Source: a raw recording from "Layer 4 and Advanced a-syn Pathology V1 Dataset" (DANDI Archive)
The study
Alpha-synuclein preformed fibrils, which seed Lewy-like aggregates, were injected into mouse primary visual cortex (V1). Neuronal calcium was then imaged in vivo to follow layer 4 activity 3-6 months after injection and, in another mouse line, activity at an advanced stage of pathology.

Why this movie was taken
It is one of many runs, spontaneous or with visual stimulation, collected across mice and ages; it was not chosen for what it shows. Live Scnn1a-Cre:GCaMP8s mouse 1149, 5 months after injection; whether it received fibrils or was a control is not stated. The run is labelled DG, read as drifting gratings; stimulus times are not stored. Two-photon imaging of GCaMP8s, mainly in layer 4 excitatory neurons, brighter when they fire; aggregates are not labelled. Left: fluorescence, fixed contrast. Right: dF/F in the same field, against each pixel's 30th percentile, 0% (black) to +159% (white); fine speckle is noise and embossed edges are motion. Raw rate 10 Hz, 4 frames averaged, so 0.4 s per frame; 150 frames, 0 to 59.6 s, excerpted from a longer run. Frames are rigidly aligned, resized and smoothed; no bleaching correction. Scale not recorded; the view may be rotated or mirrored.

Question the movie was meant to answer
Which neurons in the field change in calcium during the visual stimulation run, when, how strongly, and together or independently?

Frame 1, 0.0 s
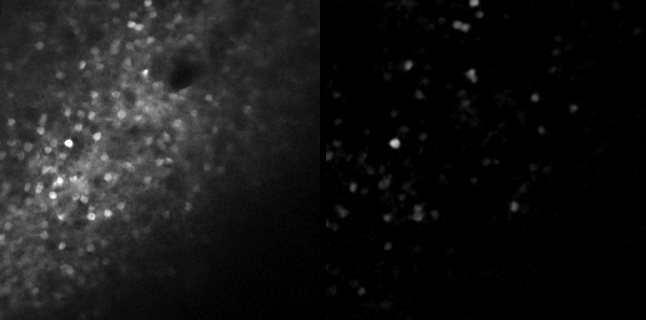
The tissue is layer 4 of mouse primary visual cortex, where small, tightly packed excitatory neurons receive thalamic input carrying the retinal signal and excite one another and the layers above. Firing opens voltage-gated calcium channels, and GCaMP8s reports the calcium that enters: a burst brightens a soma quickly, and the signal then fades as calcium is pumped out. In healthy V1, gratings drive mainly the cells tuned to the orientation shown, while locomotion and arousal can shift many cells together. Fibril-seeded aggregates might disturb this balance, but neither treatment nor aggregates can be read from these images.

Dozens of somata sit in a hazy band of labelled dendrites and axons, the neuropil. The band fades toward one corner, probably where the imaging plane leaves labelled layer 4 or signal is lost, so silence there means little. The round dark gap is probably a blood vessel, which contains no GCaMP.

The network is already sparsely active. One soma is well above its own baseline, a few scattered cells are moderately raised, and many bright somata show almost no dF/F, so their brightness probably reflects expression or resting calcium rather than current firing. Neuropil carries only a weak, patchy signal, arguing against a strong field-wide volley now.

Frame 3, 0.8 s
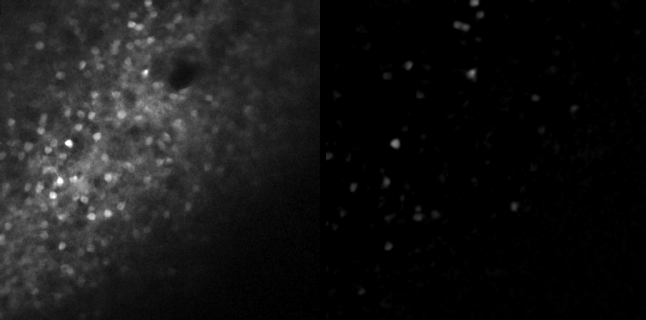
The population is settling: calcium is falling in many cells, and no new strong response has started. Faint dF/F in the neuropil and in many weakly raised somata has largely gone by 0.4 s, while the most active soma dims more gradually and is still clearly raised at 0.8 s. The fading neuropil signal was possibly the tail of shared activity that began before the excerpt.

The likely process is that firing drops and pumps and exchangers clear the calcium. GCaMP8s decays within a fraction of a second in other neurons, so the few cells that stay raised are probably still spiking at a lower rate or clearing a larger load. A slight focus shift could contribute to the neuropil loss, but the unequal fading among somata suggests that cells differ in activity. Without stimulus times, this could be a grating ending or a spontaneous lull.

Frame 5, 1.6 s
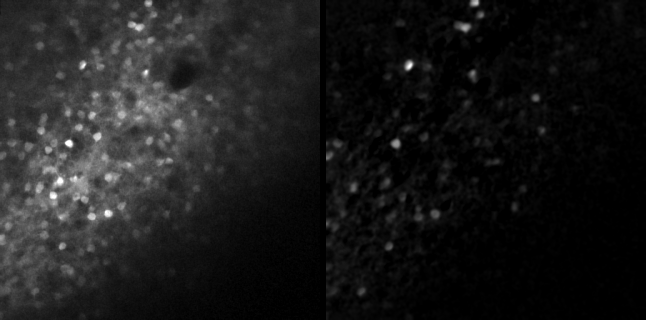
Activity is picking up again, as a weak shared upswing with strong firing in only a few cells. Neuropil fluorescence rises by roughly a tenth between 0.8 and 1.6 s, most of it in the step to 1.2 s. On top of it, one soma that was only modestly raised at 0.8 s climbs through 1.2 s to become the strongest responder at 1.6 s. A stepwise rise over 0.8 s is slower than GCaMP8s' own rise time, so this neuron is probably adding spikes over several hundred milliseconds. A few others strengthen more modestly, including one of an adjacent pair, while the soma beside the vessel stays almost flat and another gains only slightly. Cells that see the same rise in background thus respond very unequally, which fits a common input that each neuron weights differently.

The neuropil rise probably reflects renewed calcium in dendrites and axons, though the streaked texture at 1.6 s shows that the tissue has also moved slightly. A newly effective grating could recruit cells this selectively, but so could spontaneous firing.

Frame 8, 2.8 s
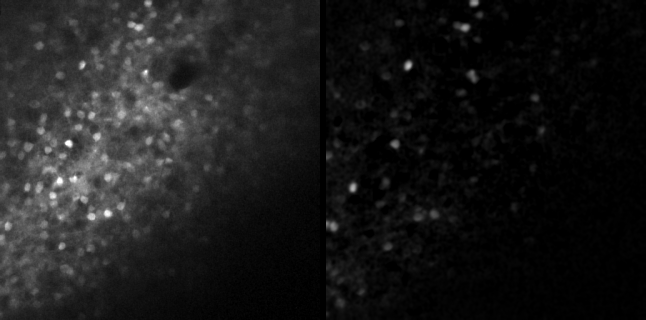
The active set is being reshuffled cell by cell while the shared upswing passes its peak: new neurons join and earlier ones hold or decline. A soma that was only moderately raised at 1.6 s climbs through 2.0 s to about 2.4 s and remains among the strongest at 2.8 s. Another, at the field's edge and lower in the same labelled band, also becomes clearly active over this interval. Meanwhile the 1.6 s leader stays high for about 0.8 s before easing, and a central soma declines slowly. Given GCaMP8s' fast decay, these plateaus probably reflect continued spiking, with the slow declines fitting adaptation or weakening input.

Beside the vessel, signal dips and then returns by 2.8 s as two touching spots, perhaps a neighbouring cell joining, although movement at the vessel edge could contribute. Neuropil dF/F is highest at 2.0 to 2.4 s and by 2.8 s has only begun to ebb, so shared input is probably still present beneath the cell-by-cell changes. Staggered onsets still leave grating-driven and spontaneous firing unresolved.

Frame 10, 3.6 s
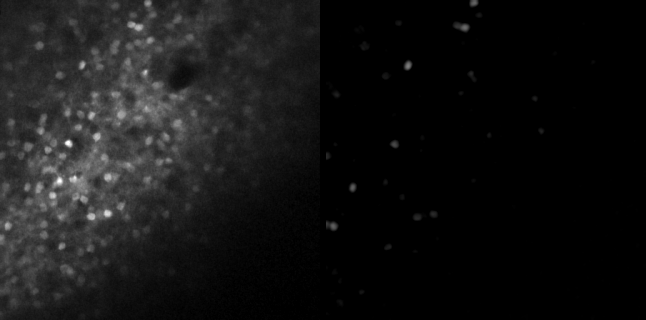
The reshuffling gives way to a shared decline: the same cells remain active, but almost all weaken and no strong new responder joins. Neuropil dF/F drops first, largely gone by 3.2 s while the leading somata have eased only slightly; those somata then dim together by 3.6 s. Persistent cells, including the edge neuron and the upper adjacent pair, stay clearly raised, whereas the two spots beside the vessel, raised until 3.2 s, fall to a faint remnant.

Probably a common input, from a grating or from arousal, is easing, with calcium clearing faster than reduced spiking replaces it. The neuropil loses about 17% of its fluorescence between 2.8 and 3.6 s, while the steadiest somata lose only about 9% of their contrast against it. A uniform dimming would cut both equally, so slight focus shift or increased blood absorption may add to the fall but cannot account for all of it. The uneven losses among active cells also point to real differences in firing.

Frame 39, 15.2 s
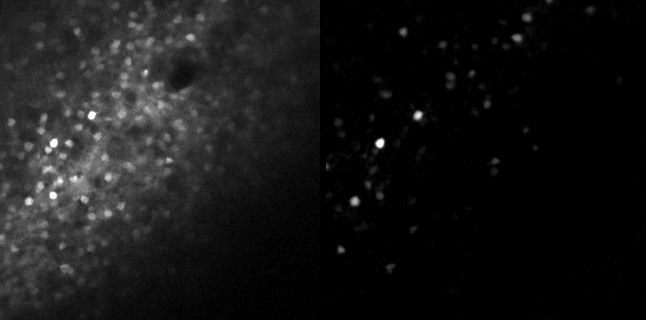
Layer 4 passes through one more upswing of the early ensemble and then, within about half a second, switches on a largely different set. From 4.0 s the neuropil recovers and the earlier leaders reach their strongest level, the 1.6 s leader, the upper adjacent pair and the edge neuron all nearing the top of the range between 4.8 and 6.4 s. At 8.0 s neuropil falls by about 15% in one step, and the field stays quiet until 8.8 s. At 9.2 to 9.6 s neuropil rises by about a fifth while a dozen somata brighten strongly, three from almost nothing to above 100%, and fine processes beside the central one fill with calcium. The old leaders fade only gradually, over 7 to 12 s.

Somata keep their places and the steadiest ones hardly change at the switch, so newly started firing explains it better than a plane shift. One soma then sits at the top of the display from 9.6 to 15.2 s, where saturation hides its ups and downs. The neuropil swells again at 13.6 s, 4 s after the previous onset; the central soma jumps with it and holds to 14.8 s, while a strong lower cell and the soma beside the vessel decline. A shared input that each cell weights differently fits this, possibly successive gratings.

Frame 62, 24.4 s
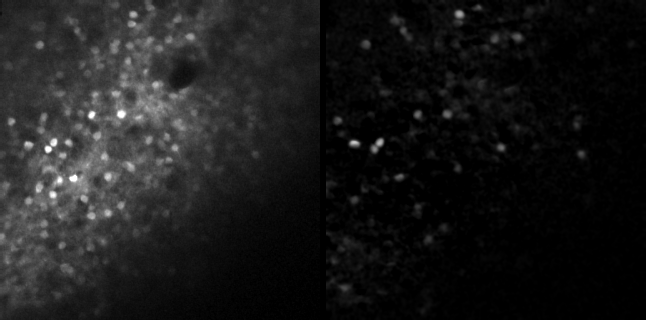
Layer 4 swells and subsides in successive shared upswings, and in the later one two touching neurons fire together. Neuropil rises from 17.6 s to a peak at 19.2 s, drops by about 14% in one step at 20.0 s, and swells again from 21.2 to 23.2 s. The touching pair is led by the soma that has been near the top of the range since 9.6 s; its quieter partner is partly raised from 16 s and joins it near the top by 21.6 s. Both stay high for about 2 s, then fall together by 24.4 s, so they probably share some input without being locked together.

The neuropil signal is broadest at 23.2 s, leaving dark, unresponsive somata standing out. A real rise in synaptic or axonal calcium fits that contrast better than uniform brightening. Another central soma has joined by 23.2 s.

Streaking from 23.6 s shows that the tissue is moving, so the animal may be moving or aroused. Two more somata in the band appear just then and persist, but their flattened outlines mean displacement may exaggerate their responses. Onsets about 4 s apart would suit repeated gratings, but arousal could add to the last one.

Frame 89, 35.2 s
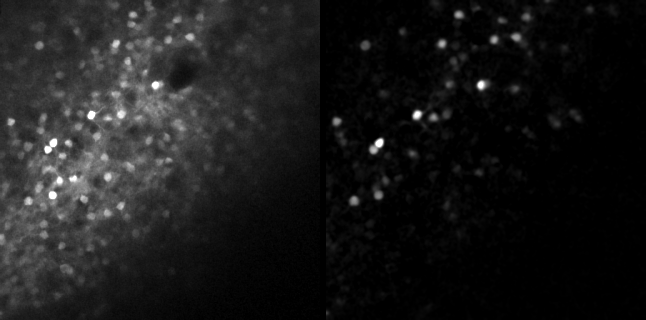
Layer 4 falls almost silent and then swells three times, each upswing about 4 s after the last, and the final one recruits a new ensemble. After the lull at 24.8 to 25.2 s, even the most persistent neuron has dropped to roughly half of the display range. Neuropil rises again at 25.6 to 27.2 s and at 29.2 to 30.8 s, with quiet periods between, and the partner in the touching pair strengthens with each rise. From 31.6 to 32.4 s only one of the pair is strongly active. At 32.8 s neuropil dF/F rises across the band, dips for one frame, and by 33.6 s the partner, a soma beside the vessel and several cells farther up the band are clearly active. This vessel-side neuron is not the one that was active until about 15 s. The vessel and some somata stay dark, favouring real calcium entry over a uniform brightening.

Responses then diverge: a small cell beyond the pair peaks by 34.0 s and fades, while a more central soma keeps climbing and stays high, and a lower cell active at 31.6 s has dropped out. Neuropil is ebbing by 35.2 s. Probably a common input starts each event, and each cell's synaptic weights and continuing spikes set its duration. The regular spacing favours repeated gratings over irregular arousal.

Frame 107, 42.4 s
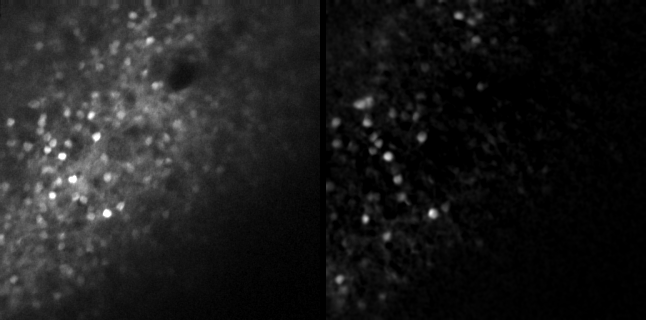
Layer 4 reaches a broad peak of shared activity and then exchanges its ensemble in staggered switches while the tissue begins to move. After a quiet moment at 35.6 to 36.0 s, neuropil swells to a broad maximum at 37.6 s, with the touching pair, the central soma and several cells up the band near the top of the range. From 39.2 to 40.8 s the pair declines, the partner to about a quarter of its earlier level and its neighbour to under half, so they share input but not an identical time course. As they fade, a neuron just above them peaks around 40.0 s, and a nearby soma first appears as a ring, as expected when GCaMP8s fills cytoplasm but not the nucleus.

A soma just below the pair jumps by 41.6 s, and a lower one by 42.0 s; both remain active at 42.4 s, when the vessel-side soma is faint. Neuropil stays raised through 41.6 s, without the deep trough that ended earlier upswings, so the new recruits fire on a sustained background. Streaking from about 38.8 s shows movement. In other mice, running roughly doubles layer 4 excitatory responses to gratings [PMC5030095], so running or arousal may sustain this background. Some cells rise while others fall, so displacement probably adds to the exchange.

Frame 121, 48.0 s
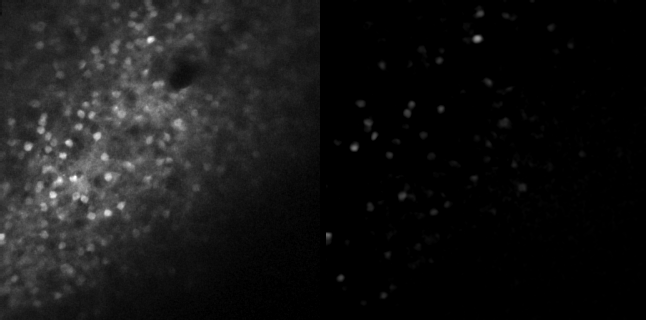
Layer 4 holds a new, broader ensemble on sustained shared activity, and that shared activity is then withdrawn abruptly. By 44.4 s, the two strongest cells of 42.4 s have weakened unequally, while cells scattered through the band are newly active. Neuropil dF/F spreads between dark, unresponsive somata and stays almost level from 44.0 to 46.8 s. That contrast fits shared synaptic drive reaching selected cells. Continued streaking shows that the tissue is moving, so arousal or running may be prolonging this drive.

Within the event, timing stays individual. The soma up the band from the vessel jumps at 43.6 to 44.0 s and stays near the top of the range to 46.4 s; another peaks at 45.6 s and fades by 46.4 s, while a small central cell climbs only then and peaks near 46.8 s. One earlier leader also partly recovers, suggesting renewed firing.

Between 46.8 and 47.6 s, the neuropil loses about 16% of its fluorescence and nearly all somata dim together, largely keeping their ranking. The steadiest somata lose only about 5% of their contrast against it, so a focus shift or increased blood absorption can explain only part of the fall, and calcium in the neuropil has probably dropped. Many somata remain weakly raised at 48.0 s, so the network is quieter rather than shut down.

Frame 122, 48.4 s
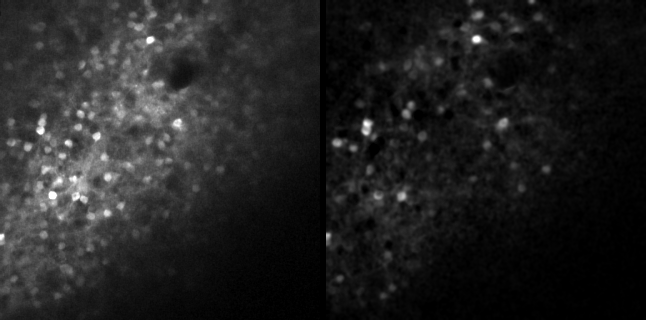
Layer 4 is driven into a new shared upswing within one 0.4 s step: neuropil fluorescence climbs by more than a fifth across the labelled band, the steepest rise so far, and a selected set of neurons fires strongly on top of it. Two touching somata at the band's outer side jump together from faint to near the top of the range, while the already raised soma up the band from the vessel strengthens and several others across the band join. These cells also brighten in the fluorescence. So fast an onset fits GCaMP8s reporting a burst of spikes, probably from a common volley that only suitably tuned or excitable cells convert into strong firing.

The steadiest somata gain only about 4% in contrast against the neuropil, so optical recovery from the preceding dip can contribute little. Some faintly raised somata also dim as others jump. Dark patches beside a few cells suggest displacement, so those smaller changes are uncertain. A grating onset or arousal could supply this drive.

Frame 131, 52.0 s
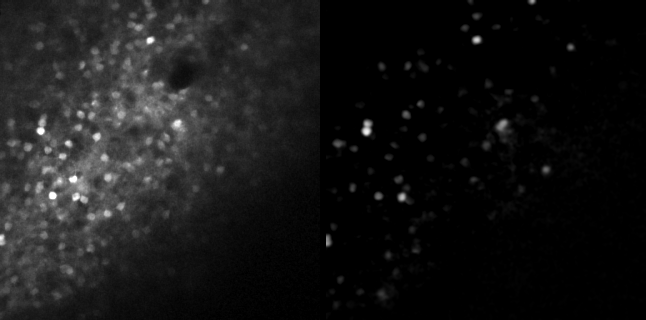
Layer 4 holds much of the 48.4 s ensemble for over 3 s, so this looks like sustained firing rather than one volley. The outer touching pair, the soma up the band from the vessel and a lower soma all stay strongly raised, far longer than GCaMP8s should take to decay from a single burst. Membership still shifts: at 50.0 s an inner-margin soma doubles its dF/F, the outer pair's lower cell outgrows its partner by 50.4 s, and a soma beyond the vessel, in weakly labelled tissue, joins at 50.8 s and remains active at 52.0 s.

Neuropil dF/F fades by 49.6 s, jumps back at 50.0 s, stays high to 51.2 s and largely vanishes by 52.0 s, leaving a faint mesh around one central soma, possibly its processes. The return at 50.0 s comes with the inner-margin cell's rise and before the streaking of 50.8 s, so it is probably a second wave of shared input riding on steadier drive to selected cells. Tissue movement from 50.8 s makes the later small changes less certain. Continued grating drive fits the persistence, but so does arousal-supported firing.

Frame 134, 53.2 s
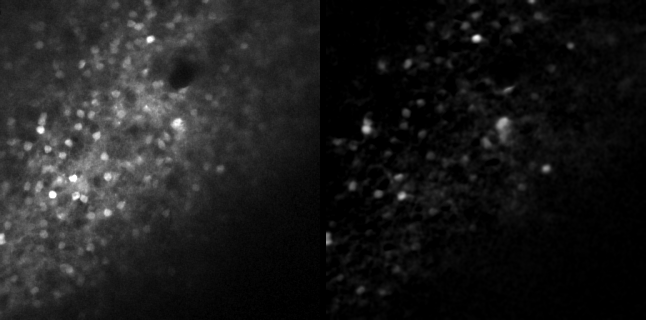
Layer 4 keeps its core ensemble, but the response is loosening cell by cell, and a broad weak signal returns only at the end. The soma up the band from the vessel stays strong throughout, so it is probably still spiking. In the outer touching pair, the upper cell fades well before its partner, again showing that shared input does not fix how long each cell fires. The soma beyond the vessel that had joined at 50.8 s has weakened, while another at the band's inner margin dips and then brightens by 53.2 s.

Neuropil dF/F flickers at 52.4 s, ebbs at 52.8 s and spreads widely at 53.2 s without a matching surge in most active somata. Subthreshold or axonal input could do this, but the rise reaches weakly labelled tissue, so recovering focus or intensity probably contributes. A sliver at the vessel edge and reshaped somata from 52.4 s indicate movement, making the central soma's downward extension uncertain: displacement, processes or a neighbouring cell could explain it.

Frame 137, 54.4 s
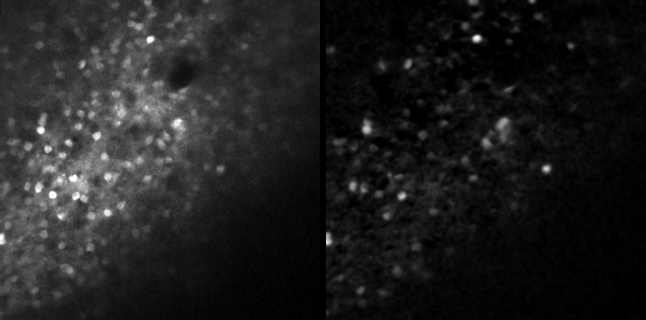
Layer 4 keeps its core ensemble firing while a few neurons are exchanged at its edges. The soma up the band from the vessel, the inner-margin soma and the lower cell of the outer pair all stay strongly raised, so selected cells are probably still spiking about 6 s after the 48.4 s upswing. Below the outer pair, one soma strengthens steadily until 54.0 s and holds, and another, beside an already active cell, appears faintly at 54.0 s and is clear by 54.4 s. Both also brighten in raw fluorescence. Meanwhile two of their near neighbours dim, which a uniform intensity change cannot explain.

Neuropil dF/F stays weakly raised in the lower band but ebbs toward the vessel. Sustained axonal or dendritic calcium could explain its persistence, although a slight tilt or focus shift could produce this uneven pattern. Beneath the large central soma, a separate smaller cell brightens as the larger one eases, making a neighbouring neuron likelier than processes for at least part of the downward extension I described at 53.2 s.

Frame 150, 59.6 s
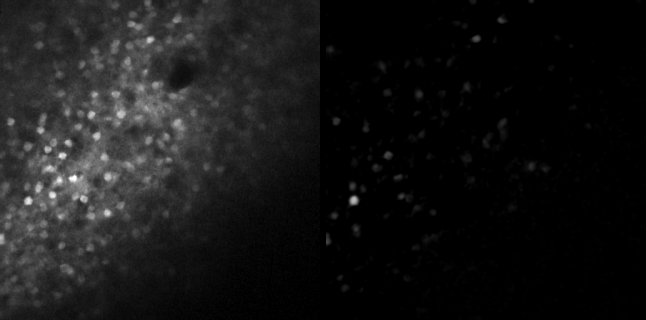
Layer 4 finally releases the ensemble recruited at 48.4 s and hands activity to a smaller set, led by a neuron from the set that dominated from about 9.6 to 39 s. The lower cell of the outer pair declines slowly but stays raised through 57.6 s, about 9 s in all; the soma up the band from the vessel, active since 44 s, is still strong then, while the inner-margin soma has faded by 56.0 s. Neuropil falls at 55.6 and 56.4 s and recovers at 56.0 and 57.2 s. Movement is slight here, so fluctuating shared input is probably the main cause, though focus shifts may contribute.

At 58.4 s the handover is clearer: the old leaders dim while diffuse neuropil dF/F rises, which uniform brightening cannot explain. A soma directly below an active neighbour switches on, is near the top of the range at 58.8 to 59.2 s and then eases, while that neighbour fades. The same exchange between these two cells occurred around 9.6 s. A central soma strengthens weakly from 58.4 s and stays raised at 59.6 s, although the neuropil has gone, so it probably has its own drive. A recurring input, such as a repeated grating, could recall the same neuron, but a small return of the imaging plane or spontaneous turnover remains possible.

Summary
Layer 4 excitatory neurons combine thalamic and local input. Spikes admit calcium, which GCaMP8s reports and pumps then clear. Neuropil calcium rises and falls about every 4 s through much of the clip, for example rising at 9.6, 13.6, 25.6, 29.2, 33.6 and 48.4 s, and each rise carries a few strongly firing cells. An early set is strongest at 4.8–6.4 s. A largely different set switches on at 9.2–9.6 s and dominates until about 39 s. From 37 to 47 s the neuropil stays raised with no deep trough, and from about 38.8 s the tissue moves often, perhaps during arousal or running. A new set is recruited at 48.4 s and some of its cells last about 9 s; at 58.4 s a neuron from the 9.6–39 s set returns.

The switches at 9.6 and 48.4 s are mainly real firing: a dozen or more somata brighten within 0.8 s while the steadiest ones hardly change. A small plane shift may still add to the slower exchange of sets, because even inactive structures look slightly more alike between the early and 53–57 s periods than between either and 9.6–38 s.

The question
Partly. Scattered somata along the labelled band change, many weakly and a minority to the top of the display, where saturation hides peak strength. They share a rhythm but differ in gain and duration: many rise together at 9.6, 33.6 and 48.4 s, while neighbours diverge at 42.4 s. The 4 s rhythm accounts for about 31% of neuropil variance. It is also clear in another grating run from this mouse (15%) and one from a second mouse (34%), weak in a third mouse (6%), and absent in two spontaneous runs (2% or less). It is therefore probably the grating cycle, although no single response can be assigned to an orientation without stimulus times. During troughs neuropil falls by 14–17% but steady somata lose about 2–10% of their contrast, so the dips are only partly optical. Treatment is unstated, so nothing here bears on alpha-synuclein.

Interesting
1. One soma stays near the display maximum from 9.6 to about 39 s, through many 4 s cycles, apart from a dip to about half near 25 s. It appears as a faint ring by 8.8 s and fills within 0.8 s, so a real calcium rise is likelier than a cell moving into view. It could be firing persistently or clearing calcium poorly. Confidence is moderate. Targeted recording, with a static second-colour label, would test this.

2. Its touching partner strengthens in episodes at about 21.6, 26, 29.6, 33.6 and 37 s, following the 4 s rhythm. They may share input at different thresholds, though signal could spill between them. Confidence is moderate. Neuropil-corrected traces aligned to stimulus times and paired recordings would test it.

3. Neuropil often fades before somata (3.2–3.6, 35.2, 59.6 s), as if common drive ends before selected cells stop firing. However, a weak neuropil signal may merely fall below the display threshold sooner. Confidence is low to moderate. Axon-targeted thalamic GCaMP, imaged with layer 4 somata, stimulus times and running and pupil records, would test this.

